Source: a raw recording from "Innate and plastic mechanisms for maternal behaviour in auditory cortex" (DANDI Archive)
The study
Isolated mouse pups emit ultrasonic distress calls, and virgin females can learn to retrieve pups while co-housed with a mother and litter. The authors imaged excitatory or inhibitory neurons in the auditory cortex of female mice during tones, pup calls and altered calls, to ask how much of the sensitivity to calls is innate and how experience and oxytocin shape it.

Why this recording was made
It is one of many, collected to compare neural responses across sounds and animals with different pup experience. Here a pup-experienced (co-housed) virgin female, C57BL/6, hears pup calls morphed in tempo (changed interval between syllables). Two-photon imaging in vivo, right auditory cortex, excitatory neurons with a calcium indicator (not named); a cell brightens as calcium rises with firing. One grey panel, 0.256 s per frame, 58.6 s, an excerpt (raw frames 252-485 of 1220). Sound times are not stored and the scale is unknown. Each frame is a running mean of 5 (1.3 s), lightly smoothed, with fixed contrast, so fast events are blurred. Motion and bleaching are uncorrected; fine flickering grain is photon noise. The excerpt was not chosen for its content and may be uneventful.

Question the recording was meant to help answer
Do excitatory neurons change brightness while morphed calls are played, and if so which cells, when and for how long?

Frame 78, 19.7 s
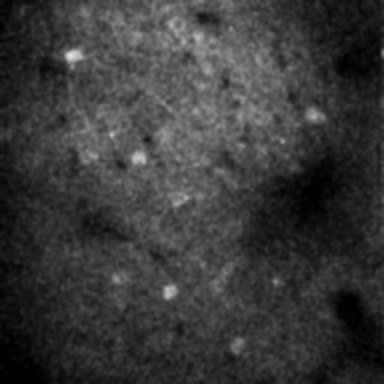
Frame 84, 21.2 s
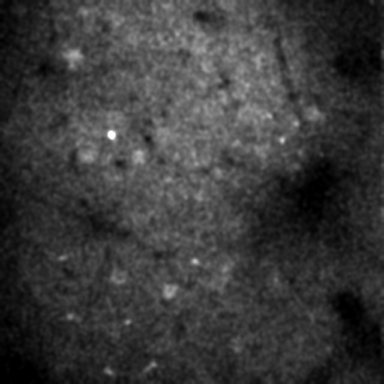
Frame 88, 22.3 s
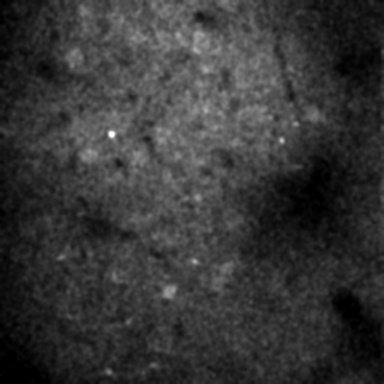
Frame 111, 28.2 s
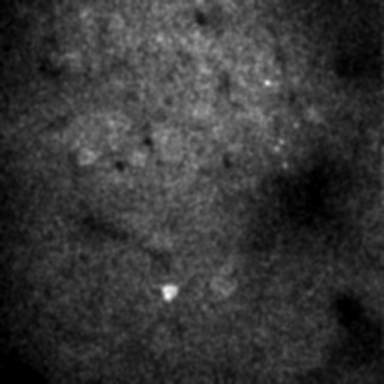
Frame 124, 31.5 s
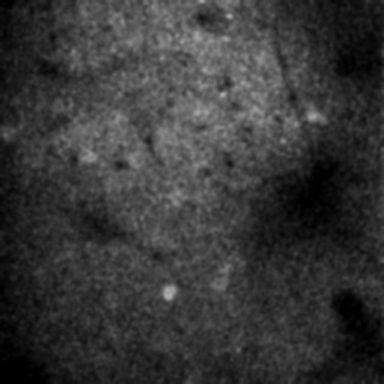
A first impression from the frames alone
A distant pair rises together about every 10 s, after no visible event near 10 s. Seen: the two cells brighten together near 19.7, 30, 40 and 50 s, while most other cells follow different schedules. Neither stands out at 0 or 10.0 s, so the spacing starts partway through the excerpt. At 58.4-58.6 s the mid-field cell is faintly returning, as it would if another event were due near 60 s. Inference: they share an input, either one repeated sound or morph in the stimulus sequence or a slow internal rhythm. The earlier notes found co-activity but no steady 10 s steps in another recording of this mouse, which favours a cause specific to this session.

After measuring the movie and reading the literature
Two distant cells repeatedly light up together
Two well-separated neurons in one mouse's hearing cortex brightened together about every 10 seconds while pup calls were played, and the same two cells paired up again in a second recording of the same spot, where the 10-second beat was only partly kept.

Sound times are not stored, so whether sound drives this pair could not be tested. What can be tested is whether the two cells act together, and when.

Two excitatory neurons, 157 pixels apart in the auditory cortex of one pup-experienced virgin mouse, brightened together during playback of tempo-altered pup calls. Against a threshold from 60 cell-free regions there are six joint rises in the clip, 9-11 s apart, all at frames 2-9 of a 40-frame (10.24 s) cycle counted from the start of recording. Four are those the reader saw. A fifth, as the clip ends, is clear in both cells; a sixth, near 9 s, is clear in the ring-shaped cell but marginal in the other, so the claim that the spacing began partway is not safe, and neither is its denial.

The display could not easily have made this. Frames are five-point running means, which blur timing and inflate correlations, but taking every fifth frame leaves r at 0.83-0.85. Motion is under about 1.5 pixels, neither cell saturates, and event maps show cell bodies. The excerpt does limit the case: it holds under six cycles.

The strongest control is rec_15980495, which proves to be the same field. There the pair was not reselected, and the cells are again each other's best partner of 12 (r=0.62), although a different pair correlates more highly overall. Pairing thus repeats in 1 of 1 testable recording. The beat repeats only partly: three of four joint rises fall in the same phase window, one is well off it, and two of five expected windows hold no joint rise. There is no 40-frame autocorrelation. This speaks against a steady internal rhythm.

A variable response to trials spaced about 10 s is my leading inference, about 55%. Nine of ten joint rises over both recordings share a phase, and three recording lengths fit a 40-frame trial. Against it, the derivative-based test gave two of four on-phase and no significant phase transfer (p=0.33), the low cell alone shows no significant period (p=0.20), the remaining cells do not lock (p=0.43 and 0.11), and the tone recording's length does not fit. Shared ongoing input, with partly accidental spacing, stays a real rival at about 35%.

The source paper could not be opened; its record mentions neither pairs nor rhythm. The nearest work opened, PMC12685297, already describes scattered, variable co-active groups in auditory cortex. What remains new is one pair in one mouse. The sound log, and separation of signal from noise correlation (method in PMC8354639), would decide it.

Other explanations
1. Shared ongoing, non-sound input (ensemble membership) with the spacing partly accidental (about 35%). For: 1386 off-cycle, no joint rise in 2 of 5 windows of the second recording, few cycles, pair chosen after looking (the maximum-r null over 692 automatic pairs has a 95th percentile of 0.85, so r=0.84-0.85 alone would not survive selection). Against: second recording tests the pair without reselection, and 9 of 10 joint rises share a phase. 
2. Steady internal 10 s rhythm (about 5%). Against: same cells show no 40-frame autocorrelation in the second recording. 
3. Motion, focus, neuropil or averaging artefact (about 3%). Against: soma-shaped event maps, local subtraction, 60 background regions as reference. 
4. Parts of one neuron (about 2%). Against: two cell bodies far apart, solo events of each cell, differing amplitudes.

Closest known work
Nearest: PMC12685297 (opened, passages): auditory cortex, repeated sounds recruit sparse, spatially intermingled, co-tuned ensembles with high trial-to-trial variability. Same: distant co-active cells with variable responses. Differs: tones; no pair followed across recordings of pup-call playback. What is left as new is only this instance: one pair, one pup-experienced mouse, two excerpts. 
PMC8376248 (opened, passages): stable ensembles over weeks in visual cortex; other area and timescale. 
PMC8354639 (opened, passages): separates signal from noise correlations in auditory cortex imaging, the test this pair needs. 
PMC7459331 (opened, passages): sparse cells respond reliably to a trained sound; here reliability is lower. 
PMC5830453 (opened, passages): sparse, heterogeneous pup-call responses; single-cell patching, not pairs.

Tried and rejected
Population locking at 40 frames: looked significant in rec_15980495 with independent cell shifts (p=0.004 to 0.0175), but not with a rigid population shift excluding A and B (p=0.11; main 0.43). 
Main-movie population period of 34 frames: driven by one burst of fine spots near raw 331. 
A joint-rise detector based on derivatives missed the 327 event in the main movie and gave 2 of 4 on-window in the second recording; the background-calibrated detector is preferred because its threshold comes from cell-free tissue, but it was built after the first and both are reported. 
Automatic pair ranking: pairs up to r=0.86 are mostly small brief spots near 21 s, so the ranking is not clean. By plain r in the second recording another pair, F-G (0.75), exceeds A-B. The whole pair matrix is only weakly stable (0.24 without A-B). 
Tone movie did not match the field (0.14).

